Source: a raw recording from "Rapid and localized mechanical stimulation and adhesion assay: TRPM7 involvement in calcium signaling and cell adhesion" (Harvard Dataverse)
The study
The authors vibrate the gel beside cultured human umbilical vein endothelial cells (HUVECs) with a glass probe, record calcium, and test how gel coating and, in another series, TRPM7 siRNA affect calcium signalling and adhesion.

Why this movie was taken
It is one of many recordings, one field each, made to compare three gel coatings; it was not chosen for what it shows. This is the low-fibronectin condition (FN; dish 1, cell 1): 20 kPa polyacrylamide with 5% of the normal fibronectin, no crosslinker, no siRNA, 37 °C. Left: DIC. Right: same field, YPet/ECFP ratio of the Cameleon calcium sensor (higher = more calcium); log colours from blue (1.5 or less) through cyan (2.0), green (2.7) and yellow (3.7) to red (5 or more). Brightness follows sensor fluorescence; colour in dim areas is unreliable. Widefield, 40x; pixel about 0.4 µm (inferred). 23 unevenly spaced frames: 1-5 every 30 s (0-120 s); 6 at 232 s, 7 at 236 s, then every 10 s to frame 19 (356 s), then every 30 s to 476 s. The stimulus (about 207 Hz, probe set 6 µm from the cell edge, then lifted) fell in the pause between frames 5 and 6 and was not filmed; probe position is not logged. Channels smoothed, background-subtracted and aligned; no bleach or drift correction.

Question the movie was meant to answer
Does the calcium ratio in the cell differ before and after the vibration, and if so where, when and for how long?

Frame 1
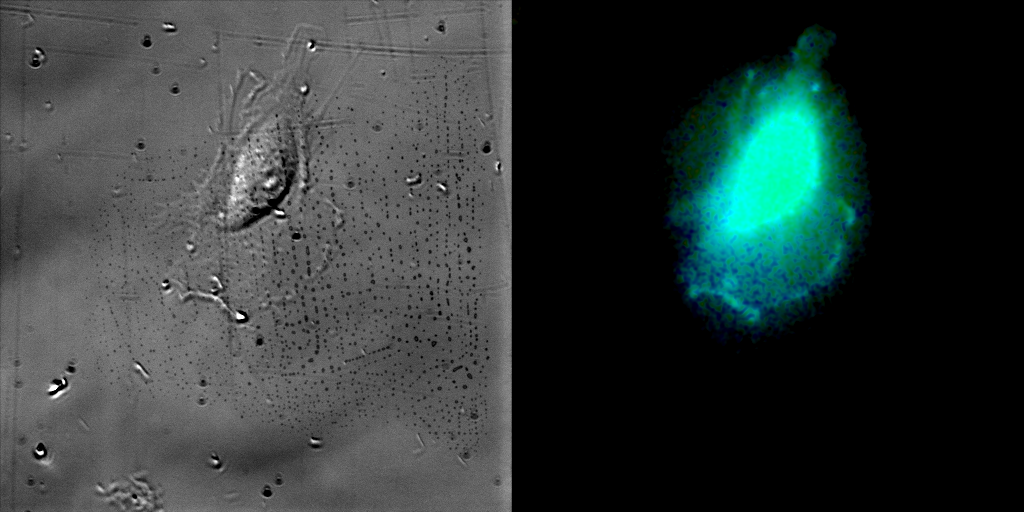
A single endothelial cell, with no neighbours touching it, sits on a soft gel carrying little fibronectin, so whatever calcium signal it makes should come from its own attachments and channels rather than from cell junctions. Endothelial cells normally keep cytosolic calcium near 100 nM by pumping it out across the plasma membrane and into the ER. In other HUVECs on vibrated gels, force opens stretch-activated channels, and phospholipase C and IP3-driven ER release then spread the signal over the cell (PMC3203865); TRPM7 is among the candidate channels. Vibrating the gel will test whether force reaches this machinery when integrins have few fibronectin sites to hold.

The cell is spread and polarised: a thick body containing the nucleus, a broad thin lamella ending in a ruffled edge on one side, and at the opposite end a tapering process with a blunt, slightly widened tip, probably a trailing tail. It is therefore attached despite the sparse ligand, though one frame cannot show whether it is migrating.

Cameleon reports an even ratio of about 2.1 to 2.2 across the body, with no hot spot or wave, consistent with rest. The body is bright mainly because it is thick and holds more sensor; the speckled, slightly lower values in the lamella, near 2, are too dim to establish a real calcium gradient. The next four frames will show whether this baseline is steady.

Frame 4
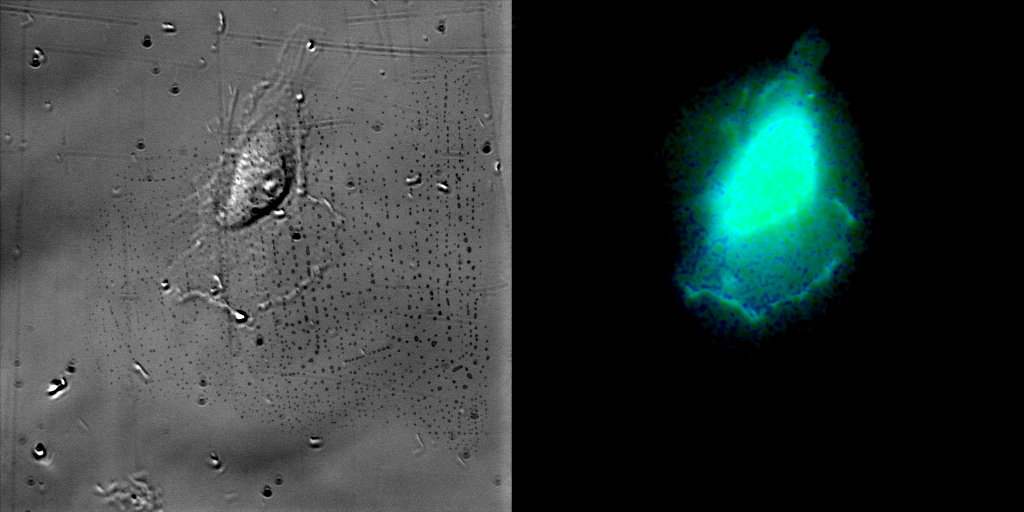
The cell fires a calcium transient on its own before any vibration, so the quiet first frame was not a steady baseline. By the recording schedule these four frames fall at 0, 30, 60 and 90 s. At 30 s Cameleon grades from about 3.2 where the tail meets the body, through 2.7 over the nucleus, to 2.0-2.2 in the lamella, still close to its rest. At 60 s the body is falling, at about 2.35, while the lamella and its ruffled edge have risen to about 2.5. The tail itself holds near 2.9 at both times, and by 90 s everything is back near its starting value.

This order suggests a wave travelling from tail to front, probably IP3-receptor release from ER, perhaps triggered by channel entry near the tail. The tail's persistent high ratio would fit entry or release continuing there; 30 s sampling cannot separate these or fix the origin. Pumps into the ER and across the plasma membrane presumably end it. Positioning the probe could also have provoked it. The body keeps its shape while the front edge continues to ruffle. Any later rise must be judged against this spontaneous activity.

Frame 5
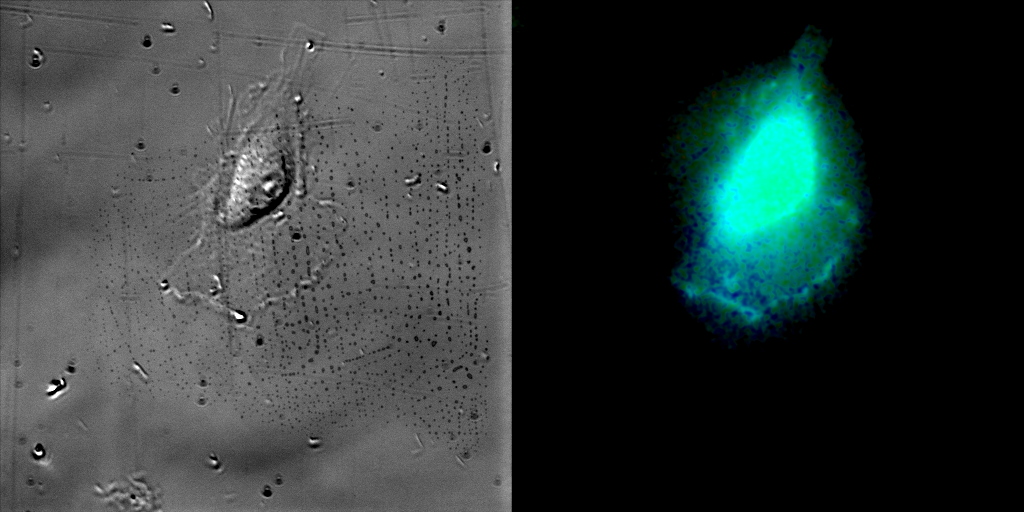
The cell has settled back to resting calcium, and this is the last look at it before the vibration: by the schedule this is frame 5, at 120 s, 30 s after the previous one. Cameleon still reports about 2 to 2.4 across the body, with no new hot spot, so pumping and leak appear balanced again after the spontaneous transient. The ruffled front edge reads slightly lower than before, which may be the end of its later recovery, but the sensor there is thin and dim.

The front keeps remodelling without a calcium rise in the body. The ruffle on the lamella's flank nearest the body has flattened and its sensor signal has faded with it, probably as local actin turns over and the membrane fold thins.

Two quiet frames make a short baseline. The stimulus falls in the coming unfilmed gap of about 112 s, long enough for another spontaneous transient to come and go unseen.

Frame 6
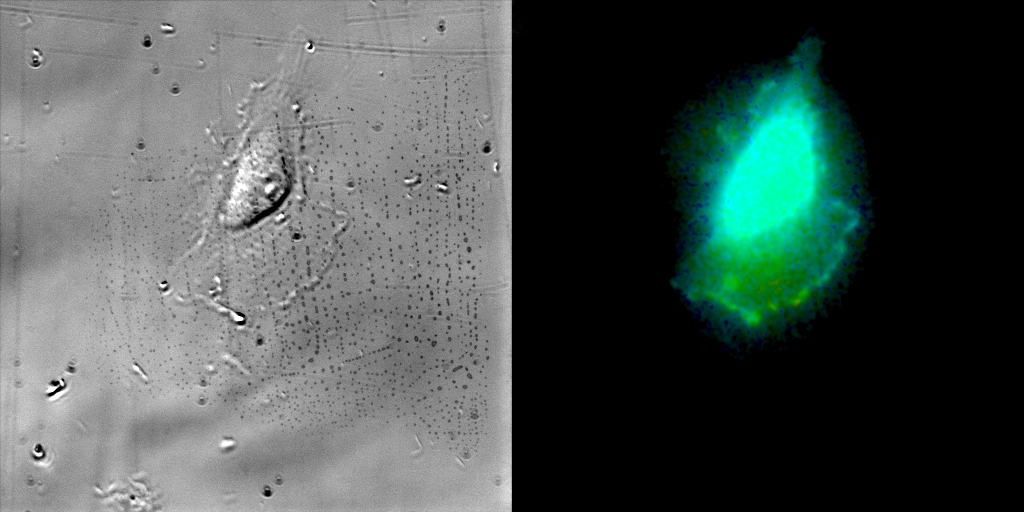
The first view after the vibration, at 232 s by the schedule, shows calcium raised at the cell's front but not in its body. Cameleon reports about 2.5 to 2.6 across the lamella, against 2.0 at 120 s, highest in its middle and lower, about 2.4, at the ruffled edge; the body stays near 2.15, unchanged from its earlier rest apart from a faint shoulder where it meets the lamella.

This could be entry through force-opened channels in the thin front, where a large membrane area feeds little cytosol and nearby pumps limit spread. In other vibrated HUVECs, responses confined near the probe are a recognised outcome, and become the usual one when ER release is blocked (PMC3203865). A large out-of-focus shadow lies on the gel just ahead of this front, absent at 120 s; it may be the lifted probe, which would put the stimulus on this side, but its identity is not recorded. The rise could also be the late stage of a wave that has left the body, although in the spontaneous transient the body was still clearly raised when the front was this high. The missing interval hides the onset, so neither force nor origin is established.

The cell stays spread and attached. Beaded ruffles have replaced straight processes beside the tail, and the flank ruffle has re-formed, probably by actin remodelling.

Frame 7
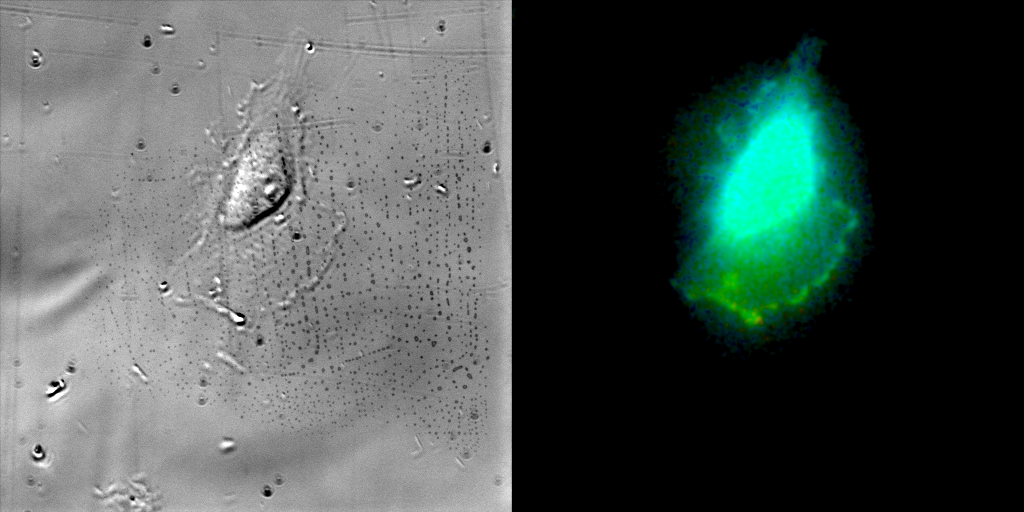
The cell's calcium rise is moving outward through the lamella toward the leading edge. By the schedule this is frame 7, at 236 s, only 4 s after the previous view. The inner lamella has started to fall, from about 2.5 to 2.4 on Cameleon, while the ruffled edge has climbed from about 2.4 to 2.65 and the corner of the front farthest from the tapering process from about 2.2 to 2.4.

An outward shift of this kind fits diffusion or regenerative release carrying calcium from the lamella's interior to its rim, or entry continuing longest at the edge. Small high spots in such thin, dim membrane may be noise or ruffle movement, so the broad band is the safer evidence.

The body remains near 2.15, so no wave has yet swept back into it. The direction is the same as in the spontaneous transient, body side to edge, so a late phase of an unseen wave is not excluded; a local rise begun in the lamella would look the same. The blurred shadow ahead of the front has moved off to the field edge, as a withdrawn probe would, though drifting material could do this too. The cell's outline and attachments hold.

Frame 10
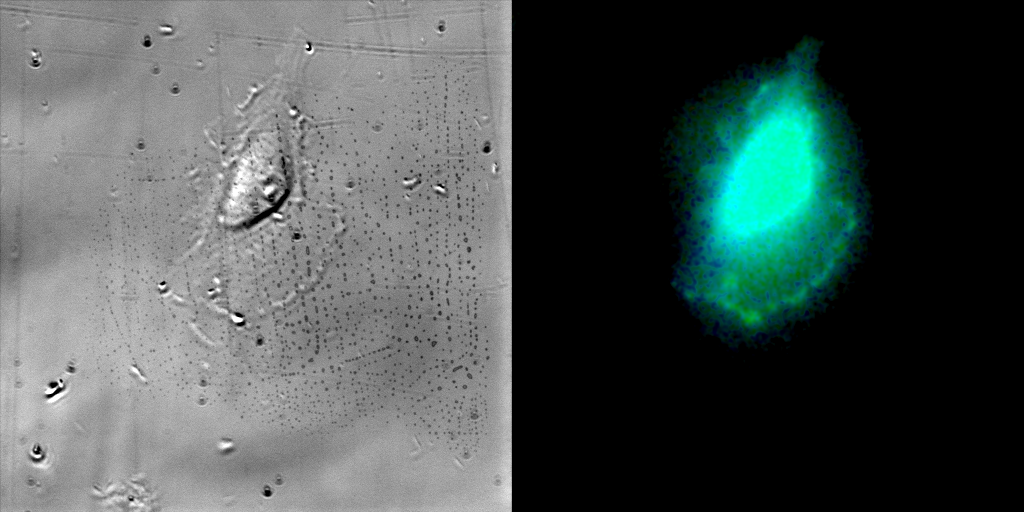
The cell is clearing the calcium at its front, and the signal never visibly invades the body. The drop is fast, then slow: by 246 s on the schedule, 10 s after the previous view, Cameleon in the lamella has fallen from about 2.5 to 2.65 to between 2.2 and 2.35, losing about half of its excess. By 266 s it is near 2.2, with only the foremost edge ruffles somewhat higher, while the body stays near 2.15.

The thin lamella probably empties quickly because plasma-membrane pumps face little cytosol, with ER uptake and dilution into the body helping. So rapid a decay suggests calcium was still entering or being released close to 232 to 236 s, rather than persisting from early in the gap.

The front also recovered within 30 s in the spontaneous transient, so the speed of clearance cannot by itself separate brief force-driven entry from the end of an unseen wave. The cell keeps its footprint, while ruffles beside its tail merge into a smoother ridge.

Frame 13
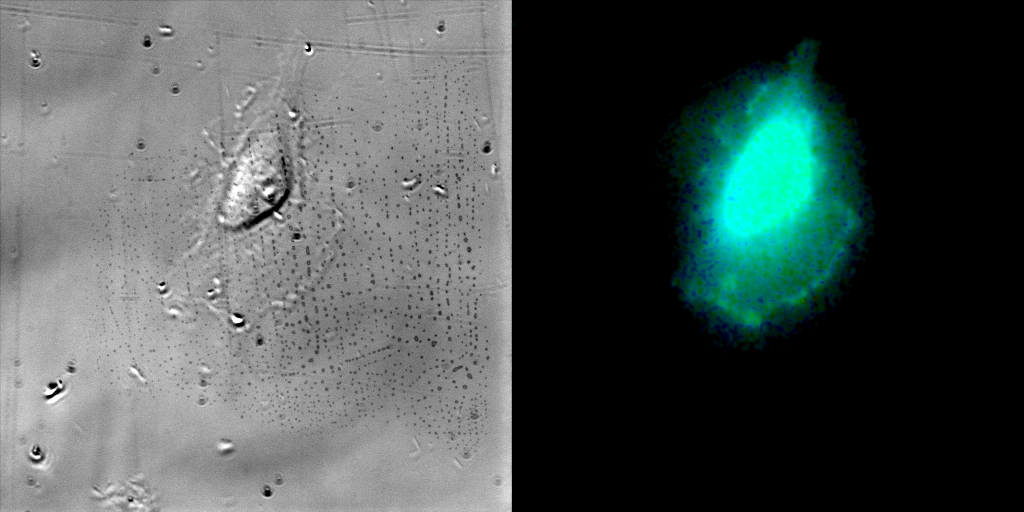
The cell is finishing its recovery and holding near resting calcium. This is frame 13, at 296 s on the schedule, 30 s after the previous view. Cameleon still reports slightly above 2 in the body. The lamella eases only from about 2.2 to 2.15, and the last high edge ruffles slip with it, the foremost one fading last. Most clearance was therefore over by 266 s, and what remains is a slow tail, as expected when pumping nearly balances leak. No new transient has fired in the 64 s since imaging resumed, so the vibration has not left this cell in visible sustained activity.

The front remodels faster than its calcium changes. The ruffled line on the lamella's flank nearest the body flattens and breaks up, probably through actin turnover. The separate strand just ahead of the opposite side is not part of that remodelling: it slides toward and past the edge, changing shape as it goes, and is probably a loose fragment drifting in the medium. Part of the edge's falling ratio may simply follow the thinning ruffles, where the sensor is dim. The front's footprint holds, while the tail process has become thinner and slightly shorter than when imaging resumed, an early sign of slow withdrawal at the rear.

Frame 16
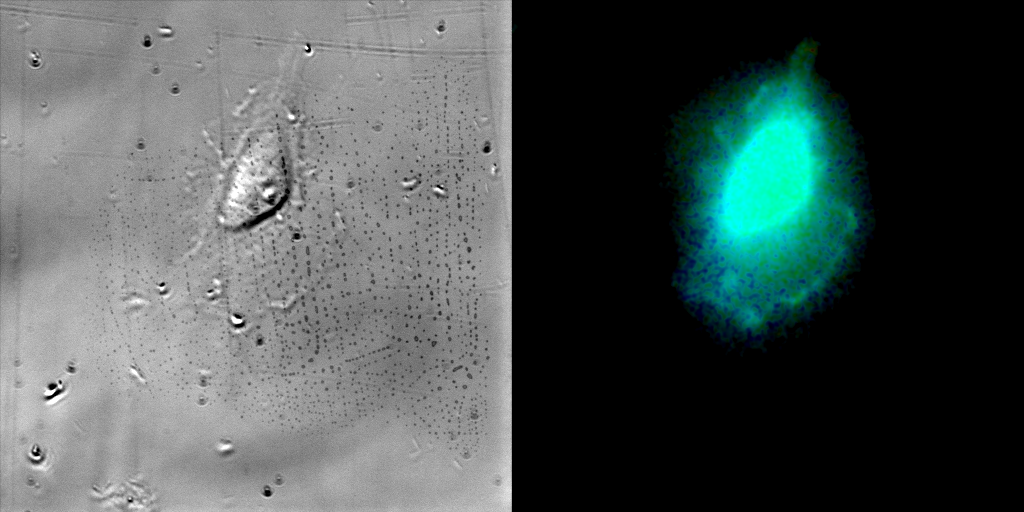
The cell has brought its front back to about its pre-stimulus level. This is frame 16, at 326 s on the schedule, 30 s after the previous view. Cameleon in the lamella and its edge ruffles slips from about 2.15 toward 2.0-2.1, with more low speckle on the flank farthest from the tapering process, while the body stays slightly above 2. Because the body holds steady, sensor bleaching is unlikely to explain the front's decline; slow pumping or thinning ruffles fit better.

The tail process does something different: after resting near 2.05 at 306 and 316 s, it rises to about 2.5, its highest since the spontaneous transient. The change is larger than the tail's scatter since imaging resumed, so it is probably a small real rise confined to this thin process, though the sensor there is dim. Local entry under tension would fit, since traction forces open Piezo1 channels in other cells without any outside push (PMC6685976).

The front keeps reorganising at resting calcium, and much of its ruffled line smooths out, probably through local actin turnover. Ruffle remodelling therefore does not need a detectable calcium rise here. The strand moving away beyond the far flank is the drifting fragment, not a new fold. The cell remains attached, 94 s after imaging resumed.

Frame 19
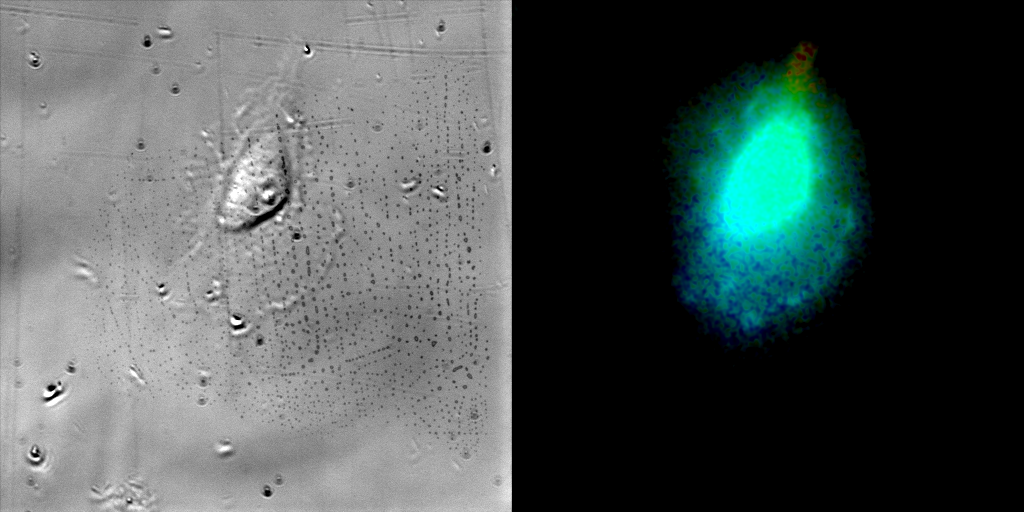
The cell is starting a strong local calcium rise in its tail process. This is frame 19, at 356 s on the schedule. Cameleon in the tail has sat near 2.4 to 2.6 from 326 to 346 s, above its earlier 2.1, then within 10 s jumps to about 3.7, with 4 to 5 toward the tip and about 2.8 where the tail joins the body. The tail is dim, but so large and continuous a rise exceeds its earlier scatter. The body is still slightly above 2 beyond its tail-side end, and the lamella is near 2 or lower.

The gradient falls away from the tip, so the source probably lies in the tail. The modest elevation of the preceding 30 s looks like a run-up, as if slow entry primed a larger release. Stretch-sensitive entry or local IP3-receptor release could trigger it, since a thin process needs little calcium to rise sharply. The tail was already withdrawing: its tip has moved several micrometres toward the body since the recording began and the process has narrowed, so tension on its last attachments is a plausible trigger.

Coming at least 124 s after the vibration, this looks more like recurring intrinsic activity than a direct response. It shares the spontaneous transient's tail-side start, though no wave has reached the body or front.

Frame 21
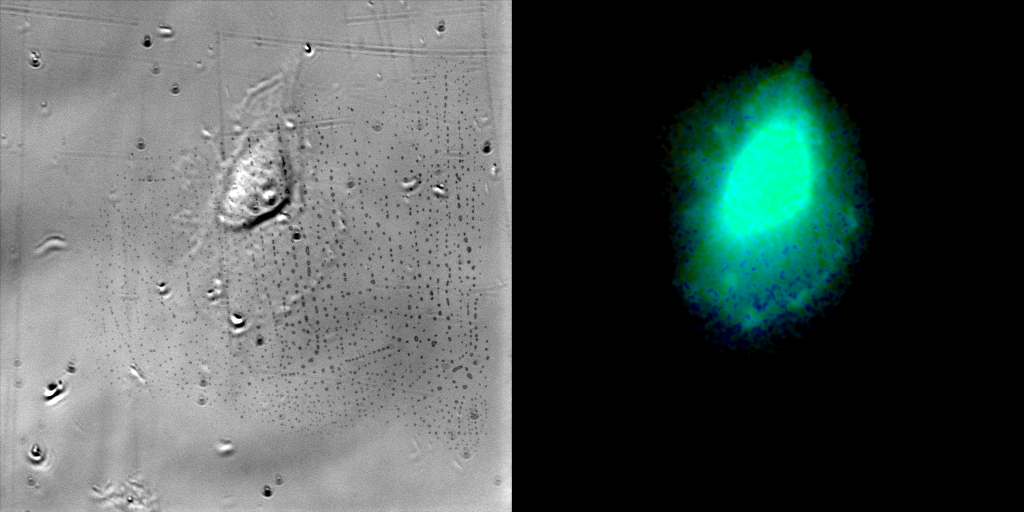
The cell has cleared the tail's calcium surge without a visible full wave, and its tail continues to withdraw. By frame 20, 386 s on the schedule, Cameleon in the tail is already back near 2.1. The tip draws in by roughly 3 µm between 356 and 416 s and the process narrows to a short point, while a fold beside it sharpens, probably as membrane and actin from the shrinking tail gather there. Rear release in migrating cells is often helped by calcium acting on myosin or calpain, so the surge may have contributed, but the withdrawal had begun before it.

The body hardly changes, from about 2.15 to 2.2 by 416 s, essentially its pre-vibration level. A slightly higher ratio at the tail's base, about 2.3 to 2.4, and along the thin margin away from the tapering process could be weak remaining entry or release, but these areas are dim and the change is small. The outer front edge stays near 2 or lower.

The tail's thin cytosol probably empties quickly through pumps and dilution into the body. A larger wave could have fallen between 30 s samples, but in the first transient the tail was still high 30 s after it was first seen raised. The front's ruffles fade and the cell stays attached there.

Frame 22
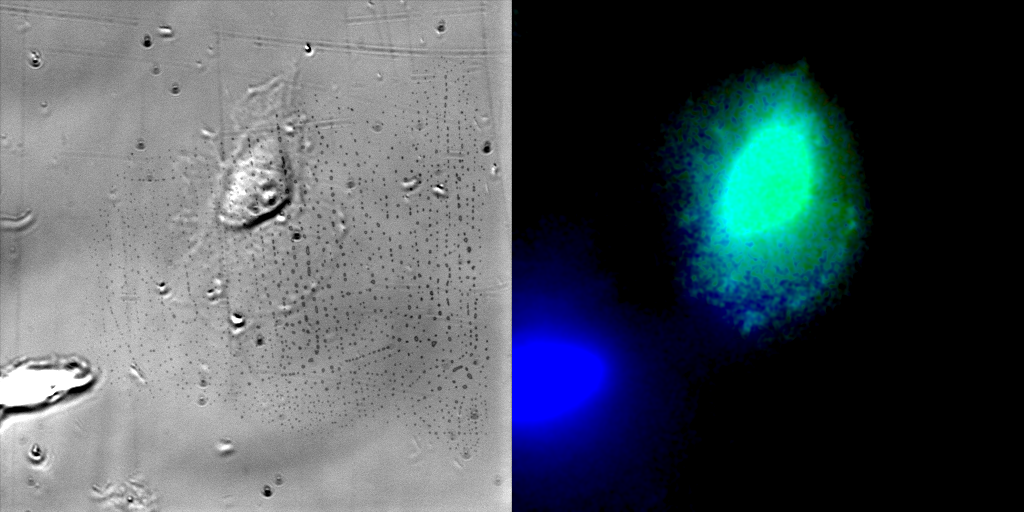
The cell pulls in most of what remained of its tail while its body holds resting calcium, near 2.2 on Cameleon at frame 22, 446 s on the schedule. In 30 s the tail tip withdraws about 4 µm, faster than at any earlier time, leaving a short stub that reads about 2.5. The stub is too small and dim to show whether a new local rise accompanies this release. The speed suggests that its last attachments are giving way, which is easier where fibronectin is sparse.

A large, bright, tapered object has also entered from the field edge on the front side, well away from the cell. It could be the returning probe, since it reaches in from the edge and overlies fixed specks on the gel, or loose debris; the movie does not identify it.

The object's very low ratio probably reflects excess signal in the ECFP channel rather than low calcium. Its glow reaches toward the lamella, where the facing flank and edge now read near 1.7, while the far flank reads about 2.3. Stray light and its effect on background subtraction could produce that opposite shift, so I would not read it as calcium leaving one side and entering the other. The front keeps its footprint, with only small changes in its ruffles, and shows no sign of contact with the object.

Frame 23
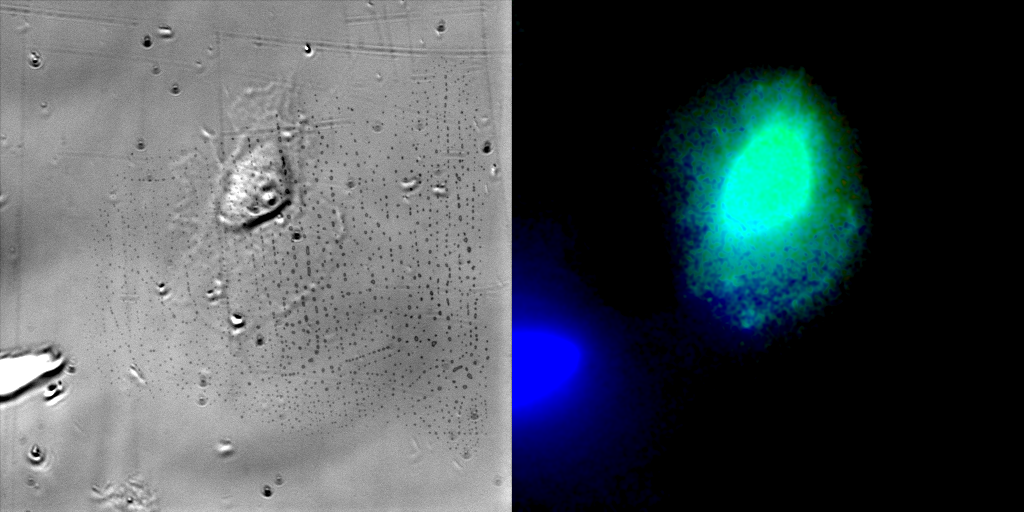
The cell ends the recording with its tail almost fully withdrawn and its calcium close to rest: Cameleon in the body is near 2.2, and the tail-side end reads about 2.3 to 2.4 with no second surge. The tip has come in about 3 µm more in the last 30 s, bringing the total to roughly 16 µm since the start, about 7 µm of it in the final minute. The tail began shortening and narrowing before its calcium surge and speeded up after it, so calcium may have helped the last attachments let go but did not start the withdrawal.

The lamella's facing flank remains lower than its far flank, although the bright object has backed toward the field edge. Its glow still reaches that side, so the contrast is not good evidence of a calcium gradient. The specks it covered reappear in place, so it passed over the gel, as a probe or floating debris could.

Overall, the front was higher at 232 to 236 s than just before the vibration, mostly cleared by 266 s and near baseline by 326 s; the body showed no rise then. With a spontaneous transient before and a tail surge at least 120 s later, brief force-driven entry remains a good candidate, but this cell alone cannot establish it.

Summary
This isolated endothelial cell keeps calcium low by pumping it into the ER and out of the cell, with brief rises superimposed. Before the vibration it fired spontaneously: at 30 s Cameleon graded from about 3.2 at the tail-side end to 2.7 over the body, the front rose to about 2.5 by 60 s, and all had recovered by 90 s. After the unfilmed stimulus, at 232-236 s, the front lamella read about 2.5-2.6, against 2.0 before, and the peak shifted outward to the edge within 4 s, while the body stayed near 2.15. About half the excess cleared by 246 s, most by 266 s, and the front was near baseline by 326 s. The tail rose slightly from 326 s, surged to about 3.7 (4-5 at its tip) at 356 s and recovered by 386 s; the body stayed near 2.2. The tail shortened throughout, by roughly 16 µm in all, fastest after 416 s, while the front stayed attached as its ruffles remodelled and faded. IP3-receptor release or channel entry could drive the calcium events; the movie cannot separate them.

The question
Partly answered. The ratio differs between frame 5 (120 s) and frames 6-7 (232-236 s), but only in the lamella and its edge. The excess mostly clears by frame 10 (266 s) and is near baseline by frame 16 (326 s), so at least 30 s of elevation was seen; its onset and peak are hidden in the gap. The body shows no rise at 232 s, although a transient there could have passed unseen. Three of five other cells recorded the same way, two on low fibronectin and one on full, were quiet before the pause and showed a rise on resuming that was strongest in one region and largely gone within about 20-60 s. A blurred object, possibly the lifted probe, also left from this cell's front side at 232-236 s. A local force response is therefore the likelier reading, and local responses near the probe are known in HUVECs (PMC3203865). The spontaneous transient (frames 2-4) and tail surge (frame 19) show that this cell also signals without concurrent vibration, so this recording alone cannot prove it. The late lamellar asymmetry (frames 22-23) is unreliable beside the bright object.

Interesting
First, the tail was already retracting before it surged at 356 s, and retracted faster afterwards. Tension on the last attachments may have opened channels, as traction opens Piezo1 in other cells (PMC6685976); calcium may then have activated myosin or calpain and speeded release. The shortening is certain, the causal link weak. Faster imaging with caged calcium, local chelation or myosin inhibition could test it.

Second, calcium rises appeared separately in the tail and front. Thin processes may act as semi-independent calcium compartments because they have much membrane and little cytosol. I am fairly confident that both rises are real, less so about the compartments. A membrane-targeted sensor and line scans, with external calcium removal or IP3-receptor block, could separate entry from release.

Third, front ruffles kept reorganising at resting ratios. Ruffling may run without a bulk calcium rise, although tiny local signals would be missed. I am moderately confident; co-imaging actin and near-membrane calcium with and without chelation would test it.

